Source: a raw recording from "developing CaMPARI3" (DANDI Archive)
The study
CaMPARI is a fluorescent calcium sensor that violet light converts permanently from green to red while calcium is high. Its fluorescence also dims reversibly on binding calcium, the opposite sign to GCaMP. To develop CaMPARI3, the authors expressed CaMPARI1 and candidate variants in mice with viral vectors and compared them by two-photon imaging of visual cortex.

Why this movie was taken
It is one of many such recordings, here CaMPARI1 variant 11 in living mouse phpV11-5 (PHP.N-capsid virus, retro-orbital injection), 80 µm deep by the recording's name, 950 nm excitation, during visual stimulation whose type and timing are not stored. Left: fluorescence, fixed contrast. Right: same area, fall below each pixel's 85th percentile in the clip, in noise units (1 black, 10 white); dimming appears white. Clip 0 to 59.6 s, 150 frames, 0.4 s apart, each averaging 12 raw frames, with smoothing (stronger on the right). It is a 172x172 px crop enlarged 2-fold; crop and excerpt were placed using the authors' traces, not at random. No motion or bleaching correction; noise mottle, tissue movement, bleaching, stray light or vessel shadows can also show on the right. Scale not recorded; orientation may be rotated or mirrored.

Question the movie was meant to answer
Does this variant's fluorescence change in visual cortex during the recording, and if so where, when, and is any change local or field-wide?

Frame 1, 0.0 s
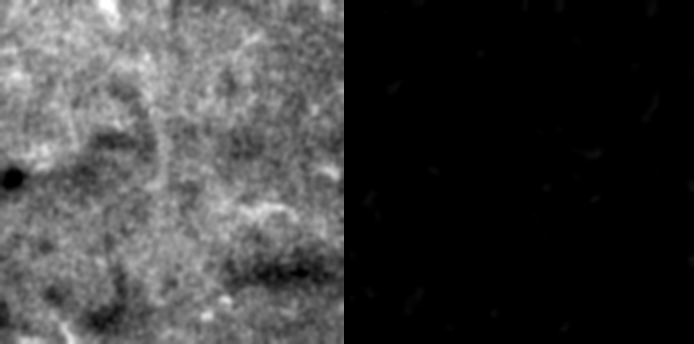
The tissue is the upper cortex of a living mouse, where neurons carry CaMPARI1 variant 11 in their cytoplasm. At roughly 80 µm, usually layer 1 or its border with layer 2, most labelled membrane should belong to apical tuft dendrites and axons rather than cell bodies. That fits the dense, finely mottled fluorescence here, crossed by a few brighter thin processes, including a long curved one near the centre that is probably a dendrite. The dark round spot at one edge and the dark elongated bands are probably blood vessels or their shadows, since plasma and blood cells carry no sensor, though unlabelled cell bodies could also leave gaps.

When neurons fire, calcium enters through voltage-gated channels, and at active synapses through NMDA receptors. Calcium-bound calmodulin in the sensor then grips its target peptide and dims the fluorophore, which recovers as pumps and exchangers clear the calcium. The experiment asks whether visual input drives such dimming, in single processes or across the shared neuropil.

At the start, the sensor is near its bright level for this clip almost everywhere: the dimming map is black apart from faint specks at noise level. This suits low calcium, but bleaching still to come would also make the first frames relatively bright.

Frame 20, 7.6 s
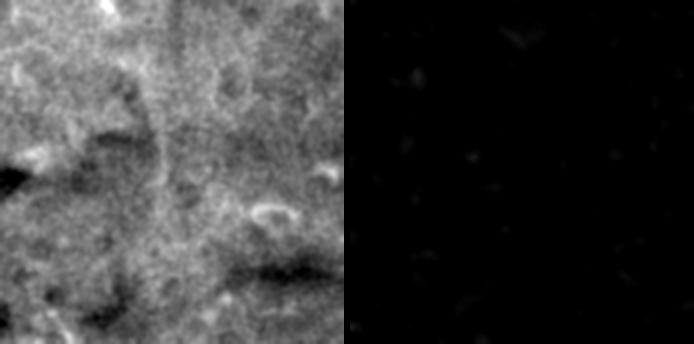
The labelled tissue dims and recovers together in the first seconds, although the dimming map stays almost black. Averaged over the whole field, fluorescence falls 1.3% from 2.0 to 3.2 s, returns almost fully by 4.4 s, then falls 2% by 6.0 s and regains about 0.6% by 7.6 s. The map hides this because it shows only dimming well below each point's bright level. Single-point noise averages out over so many points, so the swings are real changes in collected light. A small calcium rise shared by many fine dendrites and axons would do this, but so would blood absorbing more light or unsteady excitation.

No single cell or process dims apart from the field. The faint specks near 6 s are scattered and settle on nothing.

The tissue itself hardly moves: its outlines hold their places, and apparent changes in the bright arc from moment to moment are no larger than noise. Taken together, these seconds show the arc as a rim hooked around a dark core, with a second dark core beneath it. Such rims suggest that some cell bodies lie here, with sensor in the cytoplasm around a dim nucleus, perhaps in upper layer 2.

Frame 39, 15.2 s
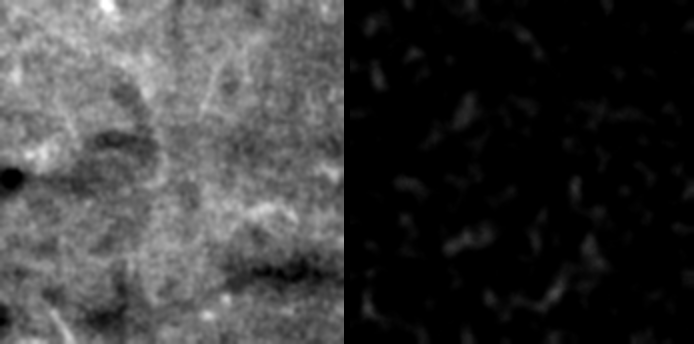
The neuropil dims together twice more, and each time it recovers. The field falls about 1.3% by 8.8 s, regains 1.1% by 10.0 s, falls 1.5% by 11.6 s and regains 1.2% by 13.2 s, then begins to fall again at 15.2 s. The faint flickers on the dimming map near 8.8 and 11.2 s are these shared troughs, broken into specks by noise. Recovery within one to two seconds excludes bleaching as the cause of the swings, while the lower level of each successive peak fits slow bleaching underneath.

A weak calcium rise shared by many dendrites and axons remains possible. No process or soma dims on its own: the elongated patches at 15.2 s are scattered and no stronger than chance would give.

Movement is a poor explanation. The arc, the central process and the rim with a dim centre farther up keep their positions and contrast within noise, and the outline of the dark profile at the edge changes by no more than about its own uncertainty. Dimming everywhere at once, without outlines changing, points to the sensor's brightness or to light loss rather than to tissue leaving focus.

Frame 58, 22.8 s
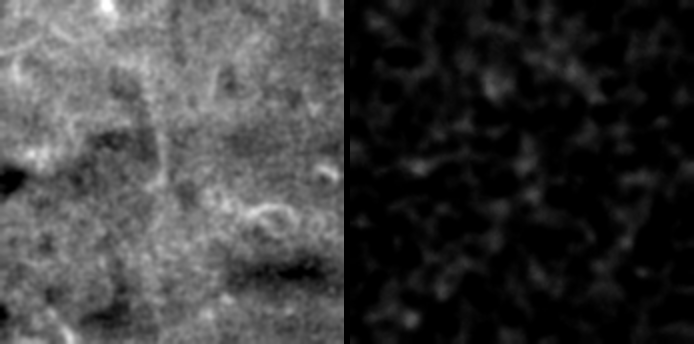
The neuropil goes on dimming and recovering as one population, on a gradually falling baseline. The field reaches troughs at 16.4, 18.8 and 22.0 s, each 1 to 1.7% below the preceding peak, and brightens by 0.7 to 1.2% between them, at 17.6 and 20.8 s. The dimming map broadens and thins in step, while its strongest patches change place, so they are noise riding on a shared change and none marks an active dendrite or soma.

The troughs come roughly every two to five seconds. A low calcium rise shared by many fine processes could recur like this. Small changes in blood volume could too: in other mice, two-photon signals from calcium-insensitive GFP in visual cortex changed by about 1% with behaviour and fell during drifting gratings (PMC12119086). Bleaching explains only the slow fall.

The brain holds still on the scale that can be measured here. The arc, the thin process in the upper half and the dark profile persist throughout, and their apparent fading and reshaping stay within single-moment noise.

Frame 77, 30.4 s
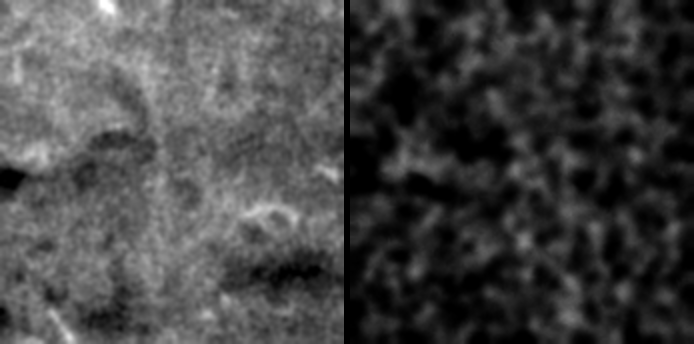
The neuropil makes its clearest shared swings so far, dimming quickly and recovering almost as fast. The field falls 1.7% from 24.0 to 25.2 s, regains 1.4% by 26.8 s, falls 1.3% by 28.4 s, regains 0.8% by 29.2 s and is down another 1.4% at 30.4 s. The dimming map follows: faint at 24.0 s, widespread at 25.2 s, sparser at 26.4 s, and broadest at 30.4 s. Bleaching cannot recover and noise averages out over the field, so neither produces these swings, though bleaching can lower the level each one starts from.

Movement does not account for them either, because the outlines hold and the contrast of the tissue does not rise and fall with its brightness. The central process, probably a dendrite, looks weaker at 30.4 s, but the loss is about a tenth of its contrast, close to what noise gives. A shared calcium rise in many fine dendrites and axons remains possible, as do blood absorbing light and unsteady excitation.

No single cell responds: a compact spot at 29.2 s does not persist. The pale strip beside the dark profile dims slightly more than the field near 30 s, at the limit of detection. Two dark cores lie beneath the bright arc, so it may border two neighbouring somata.

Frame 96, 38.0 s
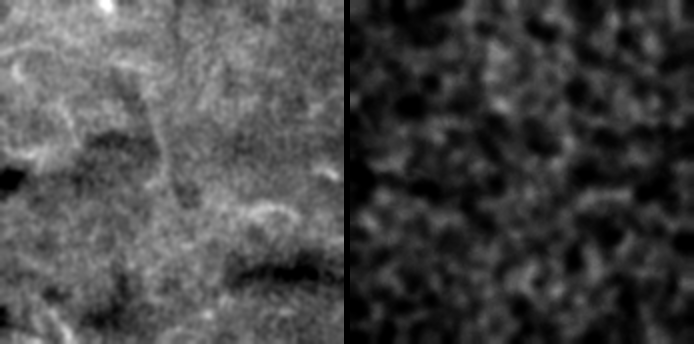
The neuropil settles into a fairly regular shared rhythm of dimming and recovery. After a trough at 30.8 s, the field brightens 1% by 32.0 s, then reaches further troughs at 33.2, 35.2 and 37.6 s, each about 1% deep and separated by recoveries of 0.7 to 1%. Every part of the field joins in and brighter tissue loses more light, so stray light added evenly to the picture is unlikely.

This pattern could reflect calcium rising together in many fine dendrites and axons, with the sensor recovering as pumps clear it. Blood absorbing light or a drifting excitation level would also scale the whole field, so a calcium cause is not established. Bleaching can supply only the gradual fall beneath the rhythm.

No neuron or process separates itself from the field. The central process, probably a dendrite, and the other thin processes remain where they were, and their apparent comings and goings are no larger than noise. The weak dimming above the bright arc at 38.0 s is equally unremarkable and does not mark an active soma.

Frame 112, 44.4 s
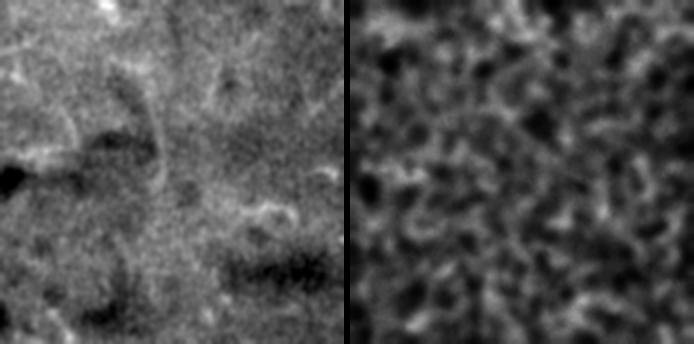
The neuropil again dims across nearly the whole field, ending with a fall of 1.4% between 43.2 and 44.4 s. Smaller shared troughs precede it at 40.0 and 42.4 s, each under 1%, with recoveries between. The central process, probably a dendrite, stays sharp at 44.4 s, and the rest of the tissue keeps its outlines and contrast, so loss of focus cannot explain the step. That leaves a shared calcium rise in fine dendrites and axons, greater absorption by blood, or unsteady excitation.

The deepest local dip so far appears just above the bright arc. A compact area, a little under half the arc's width, falls about 5% below the surrounding field from 42.4 to 43.2 s and has mostly recovered by 44.0 s. That is a plausible time course for a brief calcium rise, and its short life does not count against one. But no soma rim or process lies there, it happens once, and chance alone would give a dip this deep somewhere in so much noisy tissue. It is a weak candidate rather than a response.

Even the brightest moments now sit well below the level of 24.0 s, which probably reflects slow bleaching beneath the swings.

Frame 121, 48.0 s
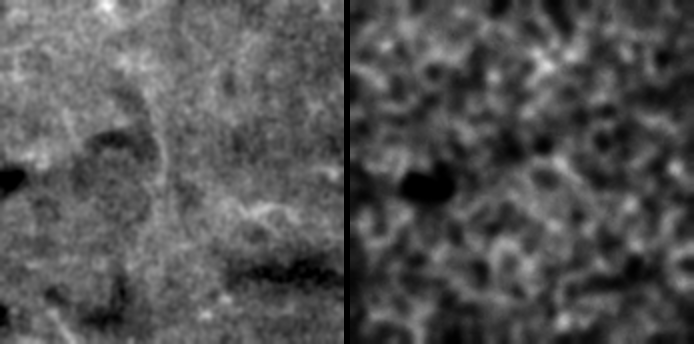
The clearest local event is a brightening that travels along a vessel-like dark band, opposite in sign to a calcium rise. It starts at 45.2 to 45.6 s near the end of the arched dark band, reaches the bend by about 47 s and extends toward the wedge-shaped dark profile by 48.0 s, where it shows as a solid black oval on the dimming map. At its peak the tissue is 8 to 9% brighter than before relative to the field.

A change in the blood is the most likely cause. A stretch with fewer red cells, a slowly passing white cell or a brief narrowing would absorb less light or let labelled neuropil fill the space, and its effect would move along the vessel. Brain movement would not, and the pale strip, the thin curved process and the arched band keep their places meanwhile. A fall in calcium along a neighbouring process would also brighten the sensor, but its track along the dark band makes that less likely.

The wider neuropil reaches a trough at 44.8 s, regains 0.6% by 46.0 s and then changes little, so partial recoveries continue. A weak patch above centre from 46.4 to 48.0 s stays close to the noise.

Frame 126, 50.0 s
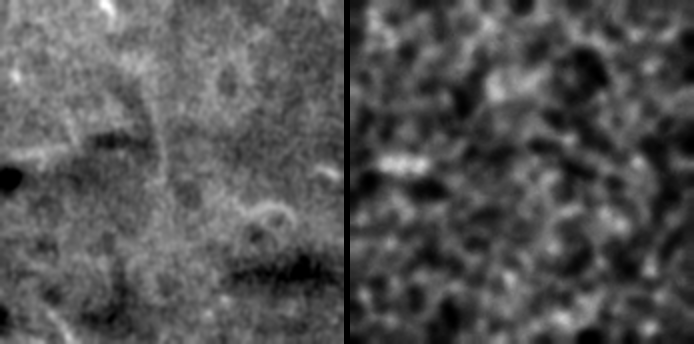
The travelling brightening in the vessel-like band ends, and the neuropil makes another shared dip and recovery. The bright patch is still strong at 48.4 s, shrinks at 48.8 s and is nearly gone by 49.2 s, so it lasted about four seconds in all, as a passing change in the blood might.

As it ends, the lower edge of the pale strip beside the dark profile dims by about 3% relative to the field between 48.8 and 50.0 s. This is the strong dimming on the map at 49.6 and 50.0 s. A calcium rise in labelled processes there cannot be excluded, but the change sits on the border of the same vessel just after the blood signal passed, so a small shift of the vessel's edge is more likely.

The whole field reaches a trough at 48.8 s and regains 0.8% by 50.0 s, which bleaching cannot do. Next to the broader dimmed patch above centre, the rim around a dim core, probably a soma and its nucleus, shows no change of contrast beyond noise, so it gives neither a focus shift nor a calcium response.

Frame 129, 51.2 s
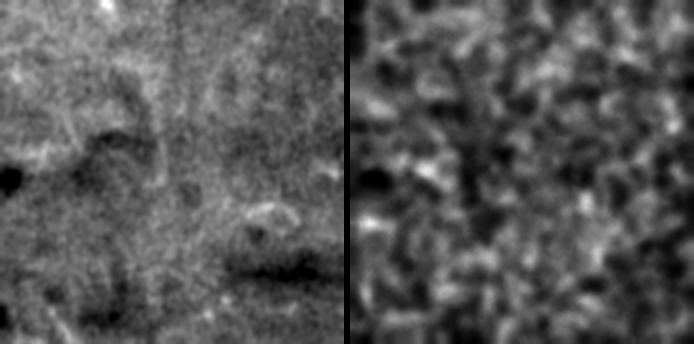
The neuropil dims slightly again as a whole, by about 0.5% from 50.0 to 50.8 s, and has barely recovered by 51.2 s. No neuron gives a distinct calcium response.

The one local change that holds is along the lower edge of the pale strip, which remains about 1.5 to 2% dimmer than the field allows for. Its persistence, after the brightening in the neighbouring vessel-like band has gone, suggests that the vessel's edge now sits slightly differently against the labelled tissue. A sustained calcium rise in the strip is less likely but not excluded.

The dimmed patch above centre breaks into weaker mottle, as noise would. The probable soma beside it, the bright arc and the central process, probably a dendrite, all keep their positions, and the small differences in how sharp they look are within single-moment noise. Nothing here shows the brain moving to another depth.

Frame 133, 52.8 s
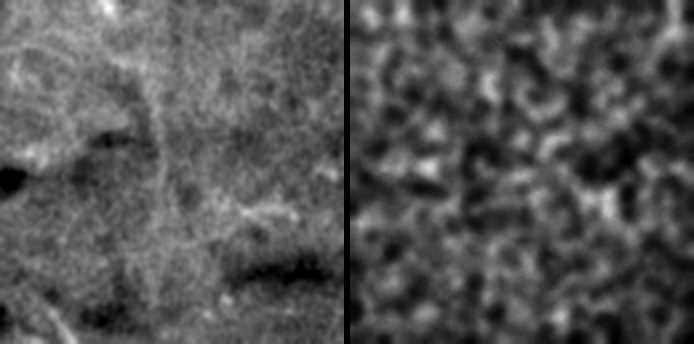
The neuropil dips a little further by 52.0 s and then recovers by about 0.5% at 52.8 s, another small shared swing without a response from any single neuron. The size is similar to the preceding dip, and slow bleaching cannot produce the recovery.

The tissue stays in place. The bright rim seems to flatten into a wavy line and the central process, probably a dendrite, seems to lengthen, but across these moments their brightness patterns differ by no more than noise. The paired dimmed patches beside the rim, the near-bright neuropil above it and the arch-shaped patch farther up are likewise no stronger than chance patches elsewhere, so none can be assigned to calcium or to movement.

The lower edge of the pale strip remains about 2% dimmer than the field, while the tip of the wedge-shaped dark profile briefly brightens near 51.6 s. Both lie on the border of what is probably a vessel, and small changes in the vessel or its blood explain them more simply than neuronal activity.

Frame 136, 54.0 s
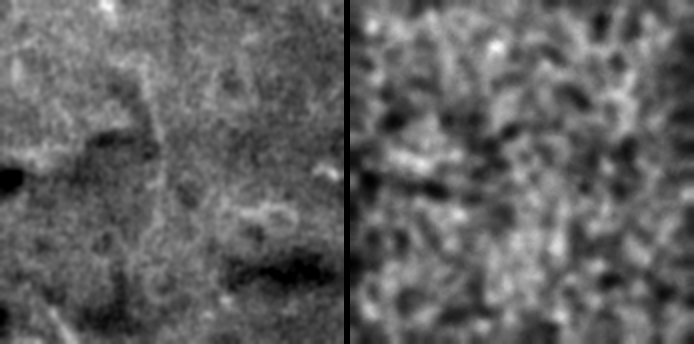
The neuropil dims across the field by about 1.3% within 0.8 s, one of the sharper shared steps, but a calcium response is still not established. Little happens by 53.2 s; the fall then comes at 53.6 and 54.0 s, and the labelled tissue as a whole looks darker. Slow bleaching would not arrive as a step, and noise averages out over so large an area.

A calcium rise shared by many fine dendrites and axons could do this. The neuropil in the lower centre, away from vessel edges, dims along with the rest, and the upper central process, probably a dendrite, stays sharp. Extra absorption by blood or a dip in excitation would look the same, because either would scale the whole field.

Movement contributes little, since the tissue's outlines and contrast stay constant within noise; the apparent curling of the rim and fading of thin processes are too small to count as a focus shift. The pale strip's lower edge, dimmer than the field since about 50 s, recovers most of that extra loss, again without involving any soma. No single soma or process stands out, and whether the dimming recovers will help judge it.

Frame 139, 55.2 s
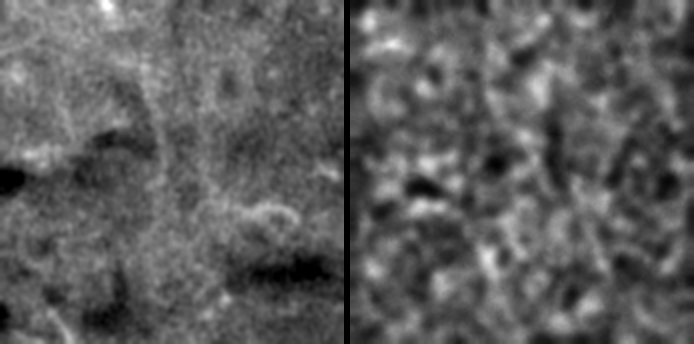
The neuropil partly recovers from the dimming of 54.0 s, brightening by about 0.5% across the field by 55.2 s. Bleaching does not reverse, so it cannot explain the step. A weak shared calcium rise that has begun to clear could, and so could blood volume or excitation returning toward its earlier level.

A narrow near-bright strip appears on the dimming map beside the central process at 54.8 to 55.2 s. It is up to about 4% brighter than its usual share of the field, which is the most that chance alone would be expected to give somewhere, so neither a process entering focus nor a local fall in calcium can be claimed. The arc and the thin processes show no change beyond noise.

Near the dark band leading from the wedge, dimmed strips flank a bright one, and the pale strip's lower edge begins to dim again relative to the field. This border has varied repeatedly, as a vessel and its contents might. The short dimmed streak beside the arc at 54.4 s and the small patch in the lower centre do not persist in a way that marks an active cell.

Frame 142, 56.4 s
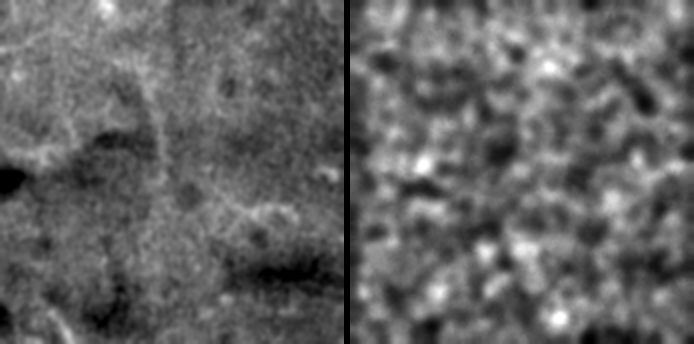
The neuropil dims together once more, reaching at 56.0 s its lowest level so far. The field falls about 0.7% from 55.2 s and is still down at 56.4 s, so this is a further shared step, of the same kind as the others but smaller than that of 54.0 s. It continues the pattern of brief troughs on a falling baseline. Bleaching can account for the baseline but not for the recoveries, and shared calcium remains one possible cause of the swings.

No neuron separates itself from the field. The beaded column of dimming between the central process, probably a dendrite, and its fainter neighbour at 55.6 to 56.0 s, and the patches in the lower centre, follow no visible process and mostly break up, as noise superimposed on field-wide dimming would. A brief calcium rise in unseen fine neurites cannot be excluded at this sensitivity.

The bright arc and the thin processes look sharper or more broken from one moment to the next, but only within noise, so they give no sign that the brain has changed depth.

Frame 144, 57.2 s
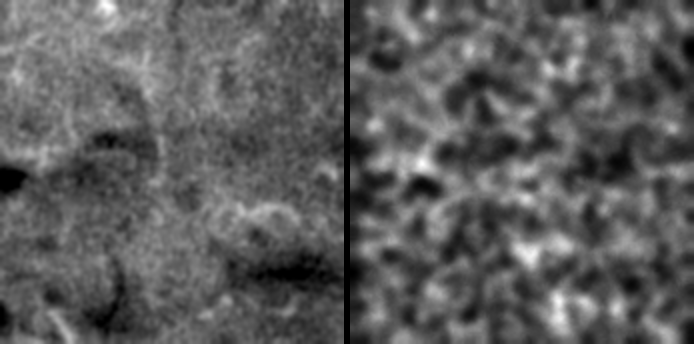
The neuropil recovers by about 0.8% across the field between 56.4 and 57.2 s, and no neuron gives a distinct calcium response. The reversal shows again that the brief troughs are not bleaching. Calcium clearing from many fine dendrites and axons would brighten the sensor in this way, though less absorption by blood or steadier excitation would too.

The recovery is shared, so the near-bright area above the rim probably stands out through noise rather than through a local fall in calcium. The rim, the central process, probably a dendrite, and the dark round profile beside it keep their shapes within noise. The fine process in the same quarter as the wedge's pale strip, but farther up, loses about a quarter of its contrast, which is large for noise but not outside it when many structures are compared; by itself it does not show a focus shift.

A dimmed patch persists beside the long dark band. It lasts longer than single-moment flicker, but smoothing in time prolongs noise as well, and it follows no visible process. Locally raised calcium there is possible but unsupported.

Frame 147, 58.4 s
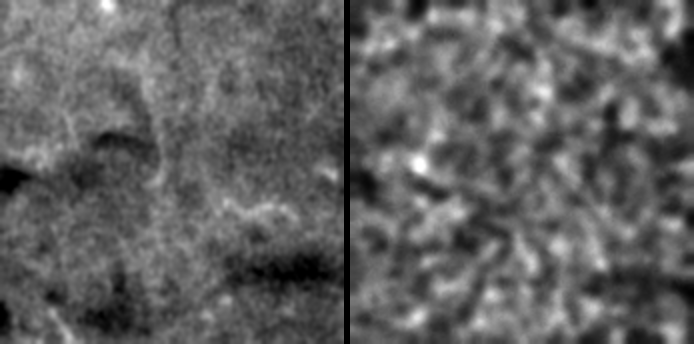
The neuropil loses part of its recovery: the field dims about 0.5% from 57.2 to 58.4 s, and weak dimming spreads more evenly over the map. This is one of the smaller shared swings. A slight calcium rise common to many neurites could produce it, as could blood or excitation, and nothing in this interval separates them.

No soma or process responds separately. The bright rim, the central process, probably a dendrite, and the curved dark profile farther down keep their positions, and their apparent flattening, sharpening and breaking up are within noise, so these moments give no evidence of tissue rocking between depths.

A compact dimmed spot remains at the pale strip's lower edge, where the tissue has been dimmer than its share of the field for much of the time since about 50 s. Because it borders the probable vessel, a slightly altered vessel edge or its contents is a simpler cause than calcium held high in one process. The dimmed streak beside the long dark band is too weak to interpret.

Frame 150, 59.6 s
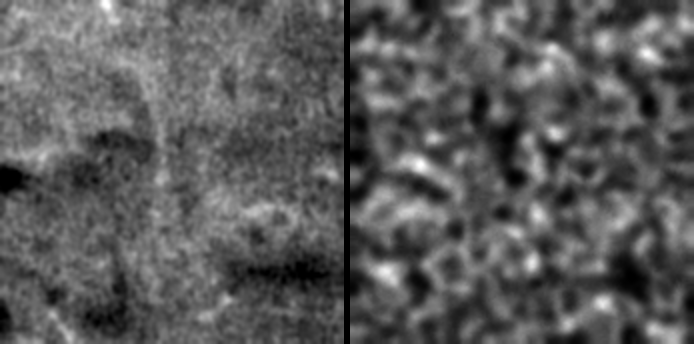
The neuropil brightens by about 0.8% across the field from 58.4 s to the end, one more shared recovery, and no neuron gives a distinct calcium response. The last frame still looks mottled because it has less smoothing in time, so its stronger patches, including the ring of weak dimming in the lower neuropil and the near-bright strip along the central process, are mostly noise.

The pale strip's lower edge remains dimmer than the field beside a near-bright streak in the adjoining dark band. The pair lies along the probable vessel and has lasted too long for noise, so a slightly altered vessel edge is the likeliest cause.

Over the minute the tissue became about 8% dimmer, nearly evenly in every part. Bleaching probably explains that trend. It cannot explain the shared dips of about 0.5 to 2%, most of them two to three seconds apart, each followed by recovery while the tissue held its place. Weak calcium signals common to many neurites are possible, but so are blood absorption and unsteady excitation, and the unknown stimulus timing prevents calling any dip visually evoked.

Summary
Neurons in upper visual cortex carry a cytoplasmic sensor that should dim as calcium enters during firing and brighten as pumps clear it. Fine neuropil supplies most of the fluorescence, with a few processes, probably dendrites, and rims that probably border somata. Two field-wide changes overlap. The tissue fades by about 8% over the minute, nearly evenly and in a steady slope, as bleaching would produce. On this ride brief shared dips of about 0.5 to 2%, most of them two to three seconds apart, from the first seconds to the last; among the clearest end at 6.0, 11.6, 25.2, 30.8, 44.8 and 54.4 s, and each is followed by partial or full recovery. The tissue holds its place: outlines drift by only a small fraction of a pixel, and the apparent reshaping of the arc and thin processes is noise. From 45.2 to about 49 s a brightening travelled along a vessel-like dark band, probably a change in its blood, and the neighbouring pale strip then dimmed slightly. No soma or process gave a distinct calcium response.

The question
Yes, the fluorescence changes, and the change is almost entirely field-wide: a slow fall plus shared, reversible dips. Noise averages out over the field, bleaching does not reverse, and the contrast of the tissue does not follow the dips, so noise, bleaching and simple defocus do not explain them. The dips scale with brightness, so stray light added evenly is also unlikely. Shared calcium, absorption by blood and unsteady excitation all remain. Locally, the deepest dip, about 5% in a compact area above the bright arc at 42.4 to 43.2 s, is no deeper than chance would give somewhere. The strongest local change is a brightening. Stimulus times are missing, so nothing can be called visually evoked; in related CaMPARI work gratings lasted 4 s with 4 or 8 s of gray between them (PMC9871923), a slower cycle than these dips. The absence of a clear local response does not show that this variant or these neurons failed to respond.

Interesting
1. The neuropil dims and recovers in unison every two to three seconds, and a deeper recording from this mouse shows similar swings. A slow rhythm of cortical activity shared by many neurites could do this. Calcium-insensitive GFP in mouse visual cortex also changes by about 1% through haemodynamics (PMC12119086). Confidence that the swings are real is high, that they are calcium low. Test with a calcium-insensitive sensor mutant, a static second fluorophore and a laser power record.

2. A brightening moved along a dark band toward the wedge-shaped profile at 45.2 to 49 s. A stretch of vessel with fewer red cells, a passing white cell or local narrowing might reveal more labelled tissue. Confidence is high in the event, moderate in a blood cause. Test with labelled plasma and fast line scans along the vessel.

3. Two dark cores lie beneath the bright arc throughout. They may be the nuclei of neighbouring labelled neurons, or unlabelled cells wrapped by labelled neurites, possibly near the layer 1–2 border. Confidence is moderate that these are cells, low on which type. Test with a z-stack and nuclear and neuronal markers.

